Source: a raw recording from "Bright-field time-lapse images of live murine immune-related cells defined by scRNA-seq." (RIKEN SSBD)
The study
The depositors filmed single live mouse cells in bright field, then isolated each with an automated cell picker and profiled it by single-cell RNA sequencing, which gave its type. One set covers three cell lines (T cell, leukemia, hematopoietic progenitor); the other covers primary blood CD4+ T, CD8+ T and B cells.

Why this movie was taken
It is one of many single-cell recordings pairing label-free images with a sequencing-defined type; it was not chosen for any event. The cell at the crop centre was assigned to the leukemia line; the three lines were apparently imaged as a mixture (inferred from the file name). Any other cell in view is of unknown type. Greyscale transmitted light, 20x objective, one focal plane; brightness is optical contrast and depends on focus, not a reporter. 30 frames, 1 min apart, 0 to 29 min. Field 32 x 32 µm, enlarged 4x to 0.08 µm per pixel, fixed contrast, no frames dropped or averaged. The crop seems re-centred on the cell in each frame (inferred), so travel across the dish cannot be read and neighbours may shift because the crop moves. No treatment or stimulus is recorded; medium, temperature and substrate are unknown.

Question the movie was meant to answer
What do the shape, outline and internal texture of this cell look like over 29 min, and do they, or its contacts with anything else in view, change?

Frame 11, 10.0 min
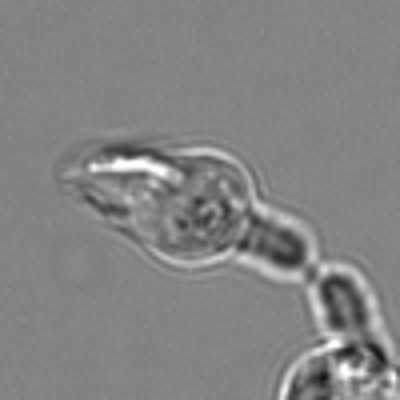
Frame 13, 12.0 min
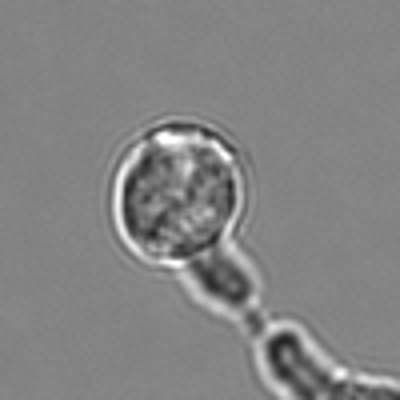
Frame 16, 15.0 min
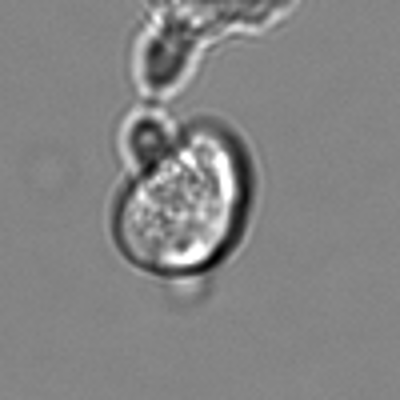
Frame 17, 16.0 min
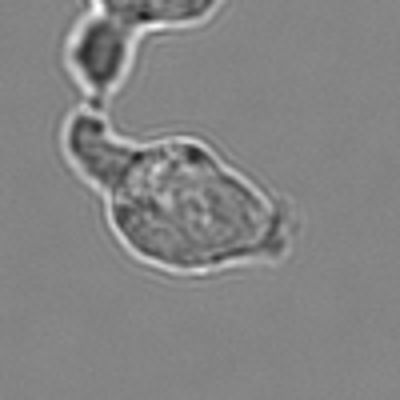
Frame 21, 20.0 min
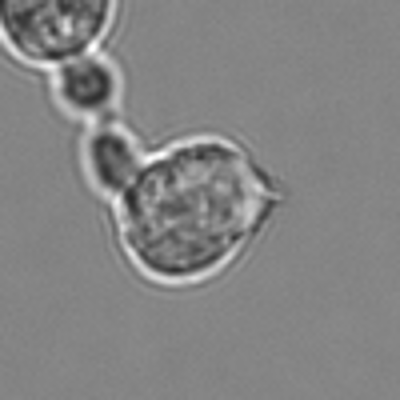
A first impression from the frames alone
A tiny dark bead persists between two matched, actively loaded stalks. From 10 min a dark bead under about 1 µm wide sits where the stalk tips face each other. It persists through reorientation, towing and reversal until 25 min, with dimmer moments at 20 and 22 min. Two stalks of similar calibre on either side give the pair mirror symmetry. Established knowledge: sister cells can stay joined by a bridge with a midbody, and leukocyte uropods can hold other cells. Inference: if this is a midbody, both daughters have polarised as migrating cells, each with its rear at the bridge, before separating, so division would set the polarity axis of both. If it is adhesive, a contact of roughly bead size holds two crawling cells uropod to uropod. Either is more interesting than chance contact.

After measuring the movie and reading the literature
Dark bead links two crawling cells' tails
In one movie of two linked mouse blood-line cells, a dark bead about 1 µm wide is seen between their tails for 15 minutes; they look most like sister cells that have not finished separating, but no division was filmed and nothing was stained, so this is untested.

The tests that would settle this (filming the division, staining tubulin or a midbody protein, typing the partner) cannot be run on this movie. What follows concerns one pair of cells.

Seen: two cells face each other by their rear stalks, with a small dark bead between the tips. I find it in 16 of 16 frames from 10 to 25 min, strongly in 14, dimmer at 20 and 22 min as first reported. It is about 1 µm wide. Summed profiles of isolated tips mostly give a bright centre and never approach its darkness, and it remains at native pixel size. No bead is found at 9 of 9 rear tips of single cells, although that detector caught only 11 of 16 bead frames. The bead is therefore real material or a real neck, not a halo.

It is not seen throughout. In 10 measurable frames before and after, the gap is bright or nearly featureless. In most the tips are closer, so it may be hidden; frame 27, with a wide gap, does not fit. Continuity over the whole movie is not shown.

The cells' loading is less clear than claimed. Using the fixed background pattern, the centred cell runs straight away from the junction in 4 of 4 steps to frames 7-10, and the junction follows. But the bead is not visible then. While it is visible, only 9 of 15 steps lead away, and in the last four frames none do. The apparent reversal at 15 min may be the crop switching cells: the chain's axis is unchanged and the paler stalk mostly stays below. The one direct image test of this failed its control, so it stays open, as does which cell was sequenced.

Inferred: daughters late in cytokinesis, with a midbody or bridge constriction, at about 65%. Two similar stalks, a central bead and a diameter slightly below three single leukemia-line cells agree, though areas overlap. Standard bridges are 1-3 µm thick. Adhesion of unrelated uropods is about 25%; uropods carry adhesion receptors. None of the five other movies has a pair, so repetition is untested.

The record does not mention this. The nearest print is a preprint stating that the bridge becomes the uropod of each daughter after abscission; daughters pulling on their bridge are also known. What is left is a single suggestive case in which rear stalks face each other before the link is broken. It is a new case of a known kind and shows no mechanism.

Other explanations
1. Adhesion of two unrelated cells by uropod tips, with or without trapped debris: about 25%. For: uropods carry adhesion receptors and may recruit other cells; tips touch without a visible bead in many frames. Against: matched stalks, central bead, no other contact in frames 11-26. 2. Tether or cytofission: about 8%. For: single cells trail tethers. Against: these are faint lines, 0 of 9 rear tips with a bead. 3. Optical halo or enlargement artefact: about 2%. 4. On the reversal: a crop switch is about 60% likely. For: unchanged chain axis on the bead; paler-cored stalk below in frames 11-13, 15 and 16-19. Against: frame 14 is opposite, frame 13 is marginal, the core difference fades or inverts later, and image correlation across the event favours no-switch slightly (10 of 20 pairs each way, means 0.36 against 0.45). That correlation failed its own control (5 of 10 and 3 of 6 within groups), so it decides nothing.

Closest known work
Nearest: PMC11142150 (opened, a check, modelling preprint). It says crawling appears to continue cytokinesis and that after abscission the bridge becomes the rear (uropod) and the poles become lamellipodia. Same polarity idea; left as new is one label-free case in mouse blood-line cells where rear stalks face each other while still linked. PMC9730121 (opened, checks, review): daughters migrate apart and pull on the bridge; tension delays abscission in HeLa. Differs in cell type and in having force data. PMC6174351 (opened, a check, review): bridge 1-3 µm thick with a central midbody; agrees on size. PMC3954838 (opened): CD4+ T cell daughters become motile and move away following cytokinesis; passages read do not describe the bridge or uropods. PMC3619129 (opened): uropod adhesion receptors, possible recruitment of other cells; supports the rival, no tail-to-tail pair in passages read.

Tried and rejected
Halo overlap as the bead's source: rejected. Enlargement as its source: rejected. My earlier claim that the bead survives towing at 8-10 µm/min: withdrawn, because that run (frames 7-10) is bead-less. Patch correlation to prove a crop switch: failed its control. Automatic detector: poor sensitivity, 11 of 16. High-gain view: saturated. Area segmentation did not separate the pair in frames 7-8 (240-270 µm2) and gave an outlier of 131 in frame 1. Frame 15-16 puts the junction about 14 µm away in one minute under either reading, unexplained. Loss of the bead after 25 min as abscission: not supported, tips stay close.

